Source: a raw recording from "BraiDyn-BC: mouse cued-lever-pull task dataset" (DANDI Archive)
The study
25 water-restricted, head-fixed mice were trained over 15 sessions to pull a lever with the right forelimb within 1 s of a tone and hold it for a water drop, while the dorsal cortex was imaged. The collection was made to relate cortex-wide activity to movement and to behavioural change during learning.

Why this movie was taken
One recording of many, not chosen for its content; training day 7 of 15, awake male VGluT1-Cre::Ai162 mouse (VG1-GC#51, 117 days old). GCaMP6s in excitatory neurons reports population calcium, not single cells, through the intact skull. Olfactory bulbs are at top, visual cortex at bottom, left hemisphere on the left. Left panel: blue-excited fluorescence, fixed contrast. Right panel: blue minus violet dF/F against each pixel's 25th percentile in the clip, -3.5% (black) to +21.6% (white); some blood-flow signal remains on vessels. 199 frames, 0-59.4 s, about 0.3 s apart, each averaging 9 raw frames, so faster changes are blurred. Spatial scale not recorded. Tones (0.2 s): 3.8, 29.9 s (successful pulls), 52.1 s (pull too short). Water: 4.6, 30.3 s. Main pulls: 4.3-7.4, 18.6-20.0, 29.9-32.3, 52.3-54.5 s, with briefer ones between. Licks: 4.2-5.9, 8.9, 18.5-19.3, 30.0-31.2, 35.2, 40.9, 47.0, 53.7 s.

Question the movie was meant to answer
Where and when does dorsal cortical activity change, if at all, and how does this relate to tones, pulls, licks, water and body movement?

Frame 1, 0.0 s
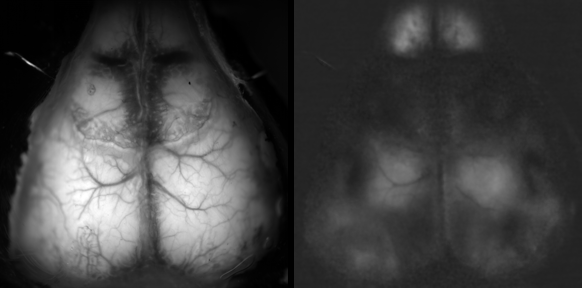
The excitatory neurons of the dorsal cortex carry GCaMP6s, so each region's signal reports the summed calcium of many cells and their processes. Frontal motor areas help plan and drive the forelimb and tongue, somatosensory areas behind them receive touch and limb feedback, and visual cortex lies at the back. In other mouse studies, movement and arousal engage much of this sheet, often in both hemispheres (PMC8324299). The experiment asks how a partly trained, thirsty mouse's cortex changes around tone, pull, licking and water.

The cortex is already active unevenly, almost 4 s before the first tone. Paired patches flanking the midline in the middle of the cortex stand about 7–8% above their baselines in both hemispheres, probably hindlimb and trunk somatosensory cortex, while frontal motor cortex and the territory just lateral to the patches stay low. A small posterior patch, probably visual cortex, is raised on the left. The olfactory bulbs are about as high, perhaps from sniff-driven mitral and tufted cells, whose output follows sniffing in awake mice (PMC3610170).

The symmetry would suit a posture shift or leg movement engaging both sides, but the load sensor reads only about a fifth of its session average over the first 2 s. Because GCaMP6s decays slowly, the patches may therefore be left from a movement just before the clip. Dark lines across the patches are vessels, where blood absorption distorts the calcium reading.

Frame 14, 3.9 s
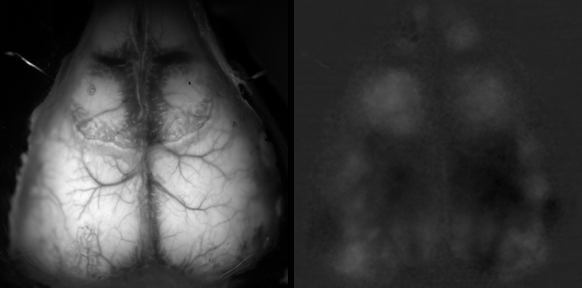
The mouse's cortex passes through two self-generated states before the tone can influence it. By 0.6 s, excitatory populations across visual and neighbouring posterior cortex surge in both hemispheres, more strongly on the left, along with a narrow medial frontal strip. Lateral frontal and anterior somatosensory areas drop below baseline at the same time. The surge mostly fades by 2.7 s, in part limited by GCaMP6s decay. No logged lick, pull or tone accompanies it and the load sensor reads only a fifth of its session average, so a gross body movement is unlikely; an internal arousal shift or an eye or face movement is more probable. The frontal dip could be reduced firing or imperfect blood correction.

Paired frontal motor patches emerge at 1.8 s, are clear by 2.7 s and persist at 3.9 s, while central somatosensory cortex stays low. Because they lead the tone by about 2 s, they cannot be cue-evoked. The body is still quiet, so they may reflect preparation or small whisker or face movements. The tone has only just sounded, and no distinct response shows yet. Olfactory bulb activity has also subsided, perhaps as sniffing slowed.

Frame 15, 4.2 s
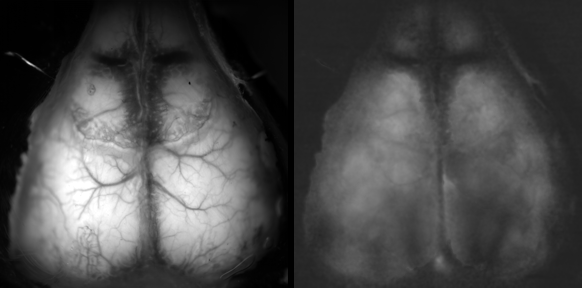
The cortex switches within one frame from a mainly frontal pattern to broad activation, as the cued action begins. Excitatory populations in both frontal motor areas rise further, and the low central somatosensory territory climbs steeply, clearly more in the left hemisphere (to about 9%) than the right (about 4%). The left side controls and senses the right forelimb that pulls the lever, so this asymmetry fits descending motor drive and limb feedback, probably with postural bracing, as the load sensor also rises in these 2 s. The bilateral frontal part may also include tongue and jaw commands, because licking starts at about the same moment.

The tone came only about 0.4 s earlier, and pull and lick onsets fall at or within this averaged frame, so cue, preparation and execution cannot be separated. Water is not yet delivered, ruling out a response to reward. Medial posterior cortex, especially on the right, lags behind. Bright edges along the midline vessels suggest a small vessel or depth change, but the brain's in-plane displacement is under a tenth of a pixel, far too little to produce this rise.

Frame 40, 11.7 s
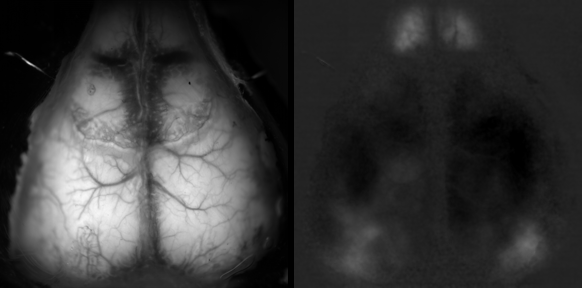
The mouse's cortex moves from broad action-related activity to a quiet state in which only posterior areas stay raised. The medial somatosensory patches, probably hindlimb and trunk, strengthen early in the pull, first on the left (about 15% by 4.5 s). The right then catches up to near-symmetry by 6.0–6.6 s, as frontal activity fades after the lick bout. Both hold through the pull and fall after release at 7.4 s. The change from left-led to paired activity suggests right-forelimb drive followed by posture or leg movement, and the load sensor reads well above average throughout.

Around the isolated lick at 8.9 s, frontal and anterior lateral areas rise again without tone or water, and the patches rebuild. Brief lever pulls are logged at 9.1–9.4 and 9.7 s, so this is probably a small uncued limb action combined with licking. Frontal cortex falls just below baseline by 10.5 s. Both visual territories then rise, peaking near 10.8–11.1 s while the load sensor is low, perhaps with a change in arousal or visual input. They are already declining by 11.7 s, when the patches have collapsed.

The olfactory bulbs dip early in the lick bout, weaken again around 9.0 s and are strong at 6.6, 7.8 and 10.5 s, possibly because breathing or sniffing changes between lick bouts.

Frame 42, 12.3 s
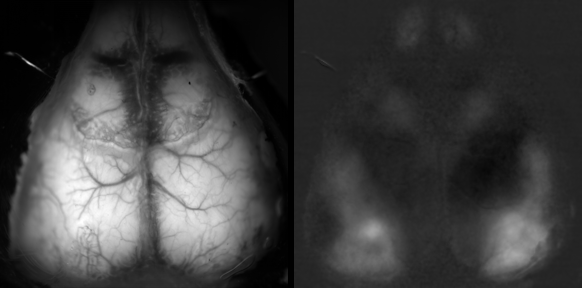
The mouse's cortex recruits more territory from its posterior focus, without a logged tone, lick, water delivery or lever pull in these frames. Excitatory populations in both visual territories, already raised at 11.7 s, change modestly by 12.0 s and then strengthen and widen sharply by 12.3 s. Bands reaching forward along the lateral cortex, probably including whisker somatosensory cortex, rise too, with only a faint hint on the right one frame earlier. Small paired frontal motor patches appear with them, while central somatosensory cortex stays below baseline, most deeply on the right.

This combination could reflect whisking with an eye movement or arousal shift, or spontaneous activity shared through long-range cortical connections. It partly resembles the posterior and medial frontal surge at 0.6 s, but whiskers and eyes are unseen. The visual lead does not prove that visual cortex drives the rest.

The olfactory bulbs fall over the same 0.6 s, perhaps as sniffing changes, so the rise is not brain-wide.

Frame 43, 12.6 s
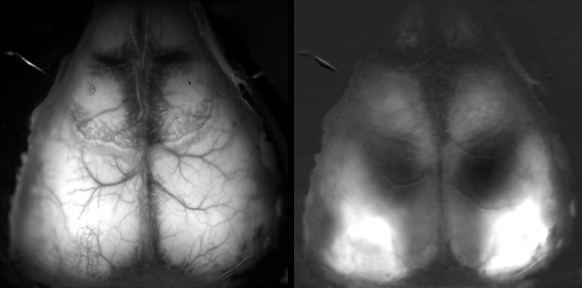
The cortex-wide event gathers speed, and excitatory populations in both visual territories now exceed the top of the dF/F display in places, so their true peak cannot be read. The raw fluorescence brightens there too, by about 16%, so calcium probably rose and the blood correction alone is not the cause. Within the same 0.3 s, the faint frontal motor patches become broad bilateral activation, the lateral bands strengthen, and medial posterior cortex, probably retrosplenial, rises from about 1% to 7%.

Central somatosensory cortex, probably limb and trunk areas, joins little and stays lowest on the right. At 4.2 s the pull raised this territory steeply, so a large limb action at this moment seems less likely than arousal, whisking or eye movement, though none of these is visible. Long-range cortical and thalamic connections could link the regions, but averaging hides their exact order. The brain's apparent displacement is only about a tenth of a pixel, worth less than 1% in smooth cortex, so it cannot explain these rises. The olfactory bulbs fade further, so the surge remains selective.

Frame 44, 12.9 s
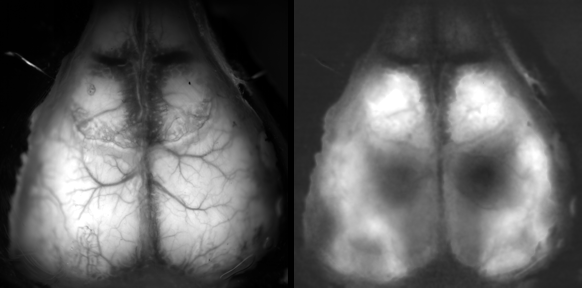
The cortex-wide event shifts its centre of activity from back to front within 0.3 s. Both frontal motor areas, only moderately active at 12.6 s (about 7%), surge almost together to over 20%, with parts passing the display ceiling. Both visual territories drop out of saturation, leaving a dimmer core on the left, while the lateral bands, probably including whisker cortex, stay strong and brighten farther forward. GCaMP6s decays slowly, so such a quick visual fall suggests firing there has dropped sharply, perhaps curbed by local inhibition, although blood correction could contribute.

This order fits a self-generated wave or staged recruitment through long-range connections, with central somatosensory cortex still low despite a small rise. Separate drives to visual and frontal areas remain possible. No tone, lick or water is logged, but a brief uncued pull begins at 13.2 s, just as this averaged frame ends. The frontal surge may therefore partly be motor preparation, even though it exceeds the frontal rise at the rewarded pull (about 10% at 4.5 s). In-plane brain displacement is negligible here and cannot explain it.

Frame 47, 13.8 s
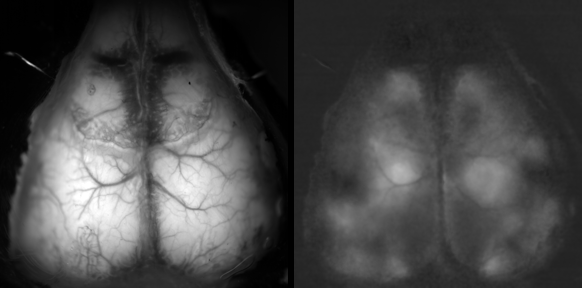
The cortex-wide event collapses into a brief uncued pull, and excitatory activity ends up concentrated in the central somatosensory territory that had stayed low. Frontal motor activity drops steeply by 13.2 s and keeps fading, while the lateral bands and visual territories weaken unevenly, leaving posterior remnants. As they fall, the central area first loses its deficit, then rises above its surroundings on the left at 13.5 s and on both sides by 13.8 s, with the left core stronger (about 13% against 9%) and more compact.

The lever is pulled from 13.2 to 13.7 s, exactly as the central area rises, so right-forelimb drive and feedback with postural movement are the likeliest source of this late, left-led stage. The patches resemble those during the first pull, probably hindlimb and trunk cortex. A late stage of the wave or rebound from suppression could add to them. No lick, tone or water is logged. Lingering blood-flow signal may contribute, but the compact paired patches favour local neural activity. The olfactory bulbs also fall back to baseline by 13.8 s.

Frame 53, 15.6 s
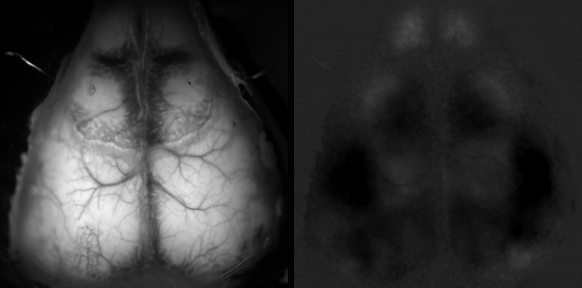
The mouse's cortex winds down from the wave and brief pull into a low state that differs by region. The paired central somatosensory patches, probably hindlimb and trunk cortex, hold until 14.7 s, with the right slightly overtaking the left by 14.4 s. Both then fade together to near baseline by 15.6 s, a gradual decline that fits reduced firing smoothed by slow GCaMP6s decay.

Frontal motor areas sink below baseline from 14.4 s, and the lateral territory, probably whisker and face somatosensory cortex, sinks further and spreads on both sides. Local inhibition or less whisking could lower firing there. However, the frontal dip comes about 2 s after that area's surge, when blood volume typically rises, so incomplete blood correction may deepen it.

The olfactory bulbs recover from 14.1 s, peak near 14.7–15.0 s and then weaken, again out of step with frontal cortex, perhaps through sniffing. Faint anterolateral frontal patches appear on both sides at 15.6 s, with no logged event to explain them.

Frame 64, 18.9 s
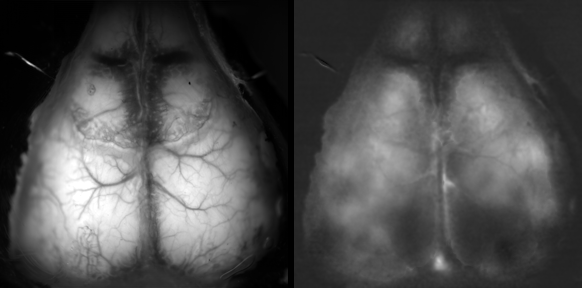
The mouse's cortex goes from a quiet, patchy state to broad activation as the animal pulls and licks without a tone. The deep lateral deficits largely fill by 16.2 s, perhaps too quickly for slow blood flow alone. Excitatory activity then stays low except for local spots in right visual and lateral cortex.

Frontal motor populations begin rising on the right at 17.4 s, on both sides by 17.7 s, and further by 18.3 s, by only 2–3%, before the logged lick (18.5 s) and pull (18.6 s). The load sensor is near its minimum from 16 to 18 s. With no cue and a still body, this lead fits internally driven preparation and strengthens that reading of the earlier pre-tone patches, though whisker or face movements remain possible.

By 18.9 s, frontal, lateral and central somatosensory areas are all strongly raised, and the central area is again higher on the left, as expected for right-forelimb drive and feedback. Medial posterior cortex lags, as in the first pull. Bright midline vessels suggest a vessel or depth change, but in-plane displacement stays below a tenth of a pixel, so the rise of about 10% is not produced by it.

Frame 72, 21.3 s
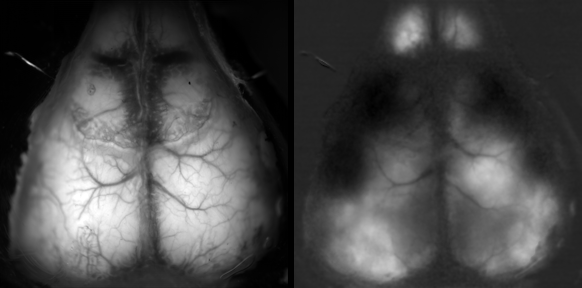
The cortex hands activity from action-related areas to central and then posterior ones as the uncued pull ends. Frontal motor populations stay active through 19.8 s, after the licks stop at 19.3 s, then fall around lever release (20.0 s) and drop below baseline with lateral, probably whisker and face, cortex by 21.3 s. Reduced motor drive fits, though delayed blood-volume changes may deepen these deficits.

The paired central somatosensory patches sharpen by 19.8 s, and the right peaks near 21.0 s at about 17%, well above the left (11%). That side is ipsilateral to the pulling limb, so right-forelimb feedback is unlikely to explain it. The load sensor stays high after release (1.6 times average from 20 to 22 s), so a leg or posture adjustment is more probable. Similar patches followed the rewarded pull, so water is not required for them.

Both visual territories rise from 20.4 s, the right out of a deficit, perhaps through an arousal or eye-movement change or with the continuing body movement. The olfactory bulbs strengthen once licking ends, supporting the proposed link to breathing or sniffing. In-plane displacement remains below a tenth of a pixel, too small to explain these later rises.

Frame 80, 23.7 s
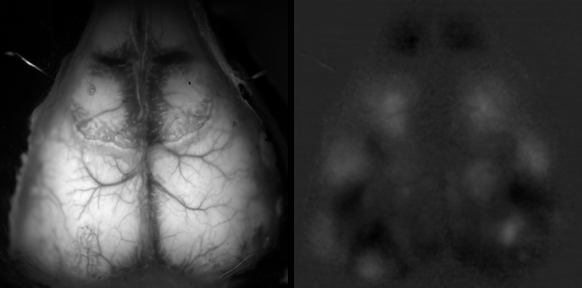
The mouse's cortex leaves its posterior-dominated state and settles into a quiet, patchy one, with no logged lick, pull, tone or water. Visual activity is still high and the frontal and lateral deficits widen at 21.6 s, yet both have largely collapsed toward baseline by 22.2 s. The load sensor also falls from well above average to near its minimum across 22 s. This joint reversal suggests that a bout of body movement ended together with a change in shared network or arousal state, with blood-flow correction perhaps adding to it.

As broad activity clears, excitatory populations form two compact, mirror-image foci at the posterior edge of the central somatosensory patches, probably trunk cortex or its border with parietal cortex. They are clear at 22.5–22.8 s and nearly gone by 23.4 s. Callosal coupling could pair them; the quiet load sensor leaves room only for a small trunk or tail movement.

Small visual spots then appear, followed by paired frontal motor and lateral patches at 23.7 s, while the body is still quiet. With the next tone 6 s away, these frontal patches are unlikely to be cue preparation. The olfactory bulbs fall below baseline without licking, so licking alone cannot explain their dips.

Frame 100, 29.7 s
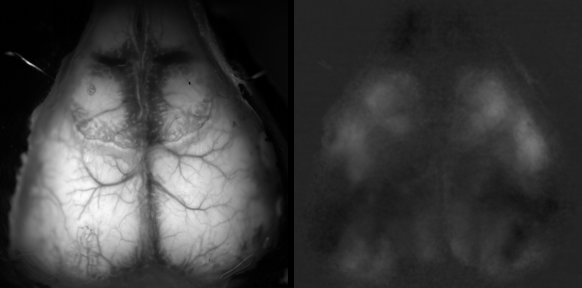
The mouse's cortex runs an action sequence around a brief uncued pull, then returns to a frontal-lateral state just before the next cue. The frontal patches at 23.7 s, unlikely to be cue preparation, lead the logged pull (24.5–25.1 s) by about 0.8 s, so they may prepare a self-timed movement. Broad frontal and central somatosensory activation follows at 24.6 s, with the load sensor almost twice its session average and no tone, lick or water. In-plane displacement is below a tenth of a pixel and cannot supply this rise.

By 25.8 s, activity concentrates in the central patches, slightly stronger on the right, with visual cortex also raised. Frontal and lateral areas then fall deeply below baseline by 26.7 s. This repeats the order after the longer uncued pull, favouring a common movement and posture sequence, with delayed blood flow perhaps deepening the deficit. The olfactory bulbs rise strongly meanwhile, then dip below baseline from 27.9 s without licking.

After near-quiet at 27.6 s, paired frontal motor and lateral, probably whisker or face, populations rise from 28.2 s and persist at 29.7 s, while the load sensor is low (0.2). They lead the tone by more than 1 s, so it cannot have started them.

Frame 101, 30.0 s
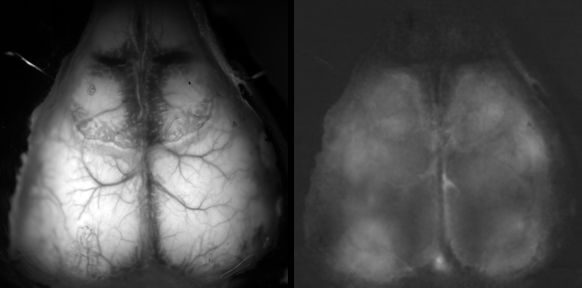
The mouse's cortex switches from a frontal-lateral state to broad activation as tone, pull and lick arrive almost together. Excitatory populations in central somatosensory cortex climb from baseline to about 6%, nearly equally on the two sides. Only the more anterolateral territory, probably forelimb cortex, is slightly higher on the left, so the left bias expected for right-forelimb drive and feedback is weak here. Both visual territories also rise, the left more strongly, while the frontal and lateral foci already active at 29.7 s change less and become embedded in wider activity. Medial posterior cortex, probably retrosplenial and parietal, again lags.

The logged pull begins within about 0.1 s of the tone, very fast for a cue-triggered reaction. The mouse may therefore already have been starting to pull, so the frontal rise from 28.2 s may be preparation for a self-timed or anticipatory action. Sound, movement and licking cannot be separated within this averaged frame, but water has not yet come. Bright midline vessel edges suggest a vessel or depth change; in-plane displacement is only a few hundredths of a pixel and cannot account for the rise.

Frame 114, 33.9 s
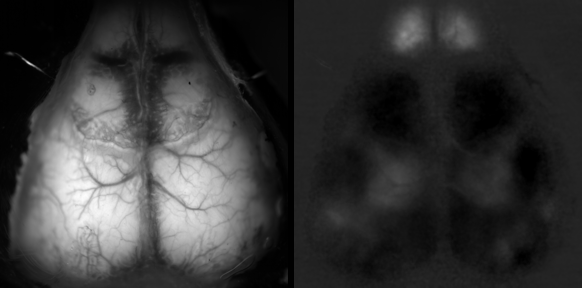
The cortex hands activity from broad action-related areas to the paired central somatosensory patches, then falls quiet after the rewarded pull. The patches, probably hindlimb and trunk cortex, are distinct by 30.6 s, with the right more compact. They strengthen late in the pull and peak at 32.1–32.4 s, around lever release (32.3 s), with arms reaching anterolaterally, perhaps into forelimb cortex. In-plane displacement is negligible then, so this peak is probably neural. Water came at 30.3 s, but similar patches followed the uncued pulls and the load sensor is high from 32 to 34 s, so posture or leg adjustment around release remains likelier than reward. The left patch outlasts the right at 33.3 s, so the earlier right-sided dominance is not a fixed feature of this sequence.

Lateral, probably whisker, deficits appear by 31.2 s, before frontal cortex sinks at 33.3–33.9 s; reduced drive or delayed blood flow could contribute. The olfactory bulbs dip early in the licking and rise by 31.8 s once it stops, again consistent with changed breathing or sniffing.

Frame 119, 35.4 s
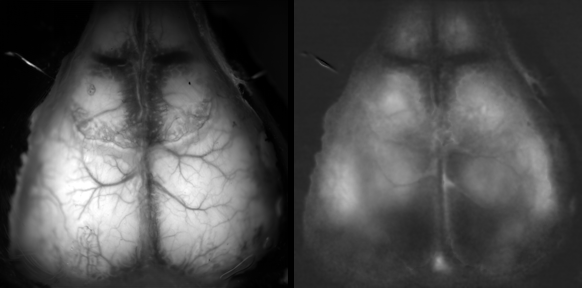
The cortex climbs from its post-pull deficits into broad activation around a brief uncued pull and a single lick, with lateral cortex recruited early. By 34.5 s, excitatory populations in both lateral bands, probably whisker and face somatosensory cortex, have swung from deficit to slightly raised in about 0.3 s, probably too fast for blood flow alone. An arc reaching into lateral frontal cortex strengthens with them by 34.8 s, before the logged pull (from 35.0 s) and lick (35.2 s), so whisking, jaw movement or internally driven preparation could start it. Two small central foci also appear, resembling those at 22.5 s.

Lateral, frontal motor and central somatosensory areas all rise steeply by 35.4 s, while visual and medial posterior cortex stay comparatively low. Without tone or water, this pattern fits a combined forelimb and orofacial action. In-plane displacement is below a tenth of a pixel and does not produce the later rise. The olfactory bulbs fade by 34.8 s, before pull and lick, then partly recover by 35.4 s, so a breathing change may precede the action.

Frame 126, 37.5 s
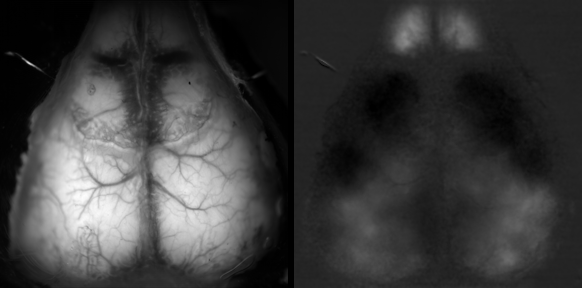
The cortex again hands activity from frontal and lateral areas to the central somatosensory patches and then to posterior cortex, this time after a brief pull (ending 35.8 s) with a single lick and no water. Excitatory populations in the paired patches, probably hindlimb and trunk cortex, strengthen from 35.7 s and stand out by 36.0 s as frontal motor activity wanes. The load sensor reads 1.4 times average from 36 to 38 s, after the lever is released, so the repeat favours a general sequence of movement and posture settling over reward or sustained pulling. In-plane displacement stays below a tenth of a pixel, so the pattern is not displacement.

Both visual territories rise by 36.6 s and outlast the patches, which fade by 37.5 s, while medial posterior cortex stays low. Frontal and anterior lateral areas fall to baseline by 36.9 s and below it by 37.2–37.5 s. Reduced firing could cause these deficits, but their lag of 1–2 s behind the surge also suits uncorrected blood flow.

The olfactory bulbs, partly raised at 35.4 s, weaken again at 36.0 s, well after the lick, and are strong by 36.6 s, suggesting that breathing or sniffing follows the wider action rather than tongue contact alone.

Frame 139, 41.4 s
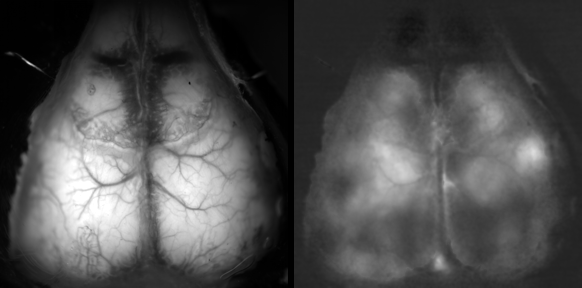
The cortex moves from its posterior state through near-quiet into a build-up that starts in lateral and frontal areas before a brief uncued pull and a single lick. Visual activity and the frontal deficits both shrink by 38.1 s. By 39.6 s, excitatory populations in paired frontal motor patches and both lateral bands, probably whisker or face cortex, are raised, about 1 s before the pull (40.6–41.1 s) and lick (40.9 s). The load sensor is near its minimum from 38 to 40 s, so this is probably preparation or face and whisker activity rather than gross movement. The right lateral focus is much stronger and peaks near 40.2 s at about 15%, so asymmetric whisking or touch on the left face could drive it. Meanwhile, left visual cortex falls below baseline, through reduced firing or delayed blood flow after its earlier rise.

Activity broadens at 40.8 s, during the pull, with in-plane displacement far too small to matter. By 41.4 s both central somatosensory patches stand out, more strongly on the left (16% against 10%). The logged right-forelimb pull fits that bias, probably with posture added. The olfactory bulbs fade by 38.4–38.7 s and dip below baseline by 40.2 s, again before the lick, so tongue contact cannot start their decline.

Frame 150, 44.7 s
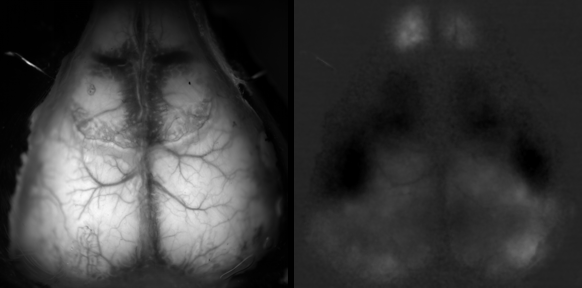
The cortex again hands activity from frontal and lateral areas to central and posterior ones, is briefly re-engaged by a second short pull, then falls nearly quiet. Excitatory populations in the central somatosensory patches, probably hindlimb and trunk cortex, strengthen by 42.0 s, and both visual territories rise by 42.6 s. The left patch leads (about 18% against 12%), a bias far larger than displacement could create.

At 43.2 s, frontal motor populations jump from about 2% to 6% and lateral areas rise with them, right after a brief pull logged at 43.0 s. The small renewed limb action therefore interrupts the decline without a tone or lick. By 43.8–44.1 s the right patch matches and then slightly exceeds the left, and the load sensor is high, suggesting a shift from right-limb drive to a leg or posture adjustment.

Frontal cortex drops below baseline by 44.1 s, and the central patches collapse by 44.7 s, leaving mainly a right visual focus. Deep lateral, probably whisker, deficits form on both sides although the earlier focus was much stronger on the right. This favours a shared firing drop, perhaps less whisking, over delayed blood flow alone.

The olfactory bulbs recover by 42.3–42.6 s while cortex is still active, then weaken, more on the right.

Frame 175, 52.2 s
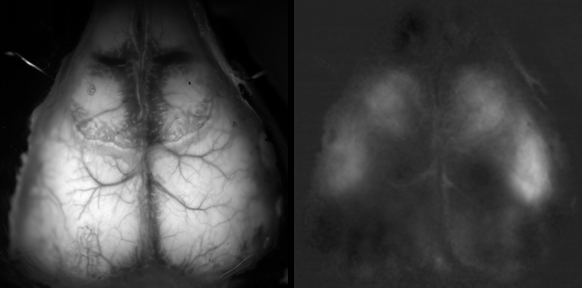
The cortex runs another sequence around a brief uncued pull and lick, then returns to a frontal-lateral state that peaks before the third tone. Frontal motor patches present at 45.6–45.9 s and a right lateral focus at 46.2–46.5 s precede the pull (46.8–47.3 s) and lick (47.0 s), which bring broad activation. In-plane displacement is only a few hundredths of a pixel and does not supply it. By 48.6 s, excitatory activity has moved to the central somatosensory patches, stronger on the right, and to both visual territories, while frontal and lateral areas sink. Visual cortex alone stays high at 49.8 s, mainly on the left.

Paired frontal motor patches and lateral bands, probably whisker and face cortex, grow from 50.1 s to about 11% in frontal cortex at 51.6 s and 15% in the right lateral focus at 51.9 s. The load sensor is at its minimum. Both are already declining at 52.2 s, just after the tone, so the build-up came first and no tone response adds to it. All three tones thus find frontal cortex already raised, but uncued pulls have similar lead-ups, so self-paced preparation or whisking fits better than a cue response. Central somatosensory cortex is still low at 52.2 s, so the pull's broad activation has not yet developed. The olfactory bulbs dip again before licking.

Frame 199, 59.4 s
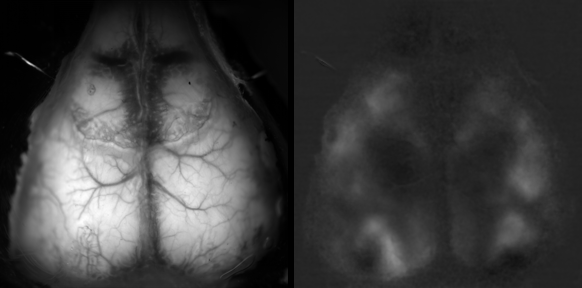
The cortex runs the same front-to-centre sequence after the third, unrewarded pull, then rebuilds a frontal-lateral state without a tone or logged lick. Excitatory populations in frontal, lateral and central somatosensory areas are broadly active at 53.4 s, just before the lick. The central patches peak near 54.0 s and dominate by 54.6 s, as the lever is released. By 55.8 s the right patch leads (about 12% against 9%) and frontal cortex is below baseline, deepening to 56.4 s, despite a very brief pull at 55.7 s. The load sensor reads 1.7 times average from 54 to 56 s. With water withheld, the sequence cannot depend on reward, and no distinct omission response stands out; movement and posture settling remain the likelier drivers.

The strongest lateral deficit at 57.0 s falls in the right lateral area that led at 52.2 s, so delayed blood flow may add to reduced firing. The olfactory bulbs peak at 55.8–56.1 s after licking, then dip below baseline by 57.9–58.2 s.

Paired frontal and lateral foci rebuild around low central cortex and are strongest near 58.8 s, with the load sensor low. They are already weakening at 59.4 s, when small visual foci appear beside darker cores, perhaps because only some visual areas or retinotopic zones are engaged. This state's return without a cue or body movement again favours self-generated changes in arousal or preparation.

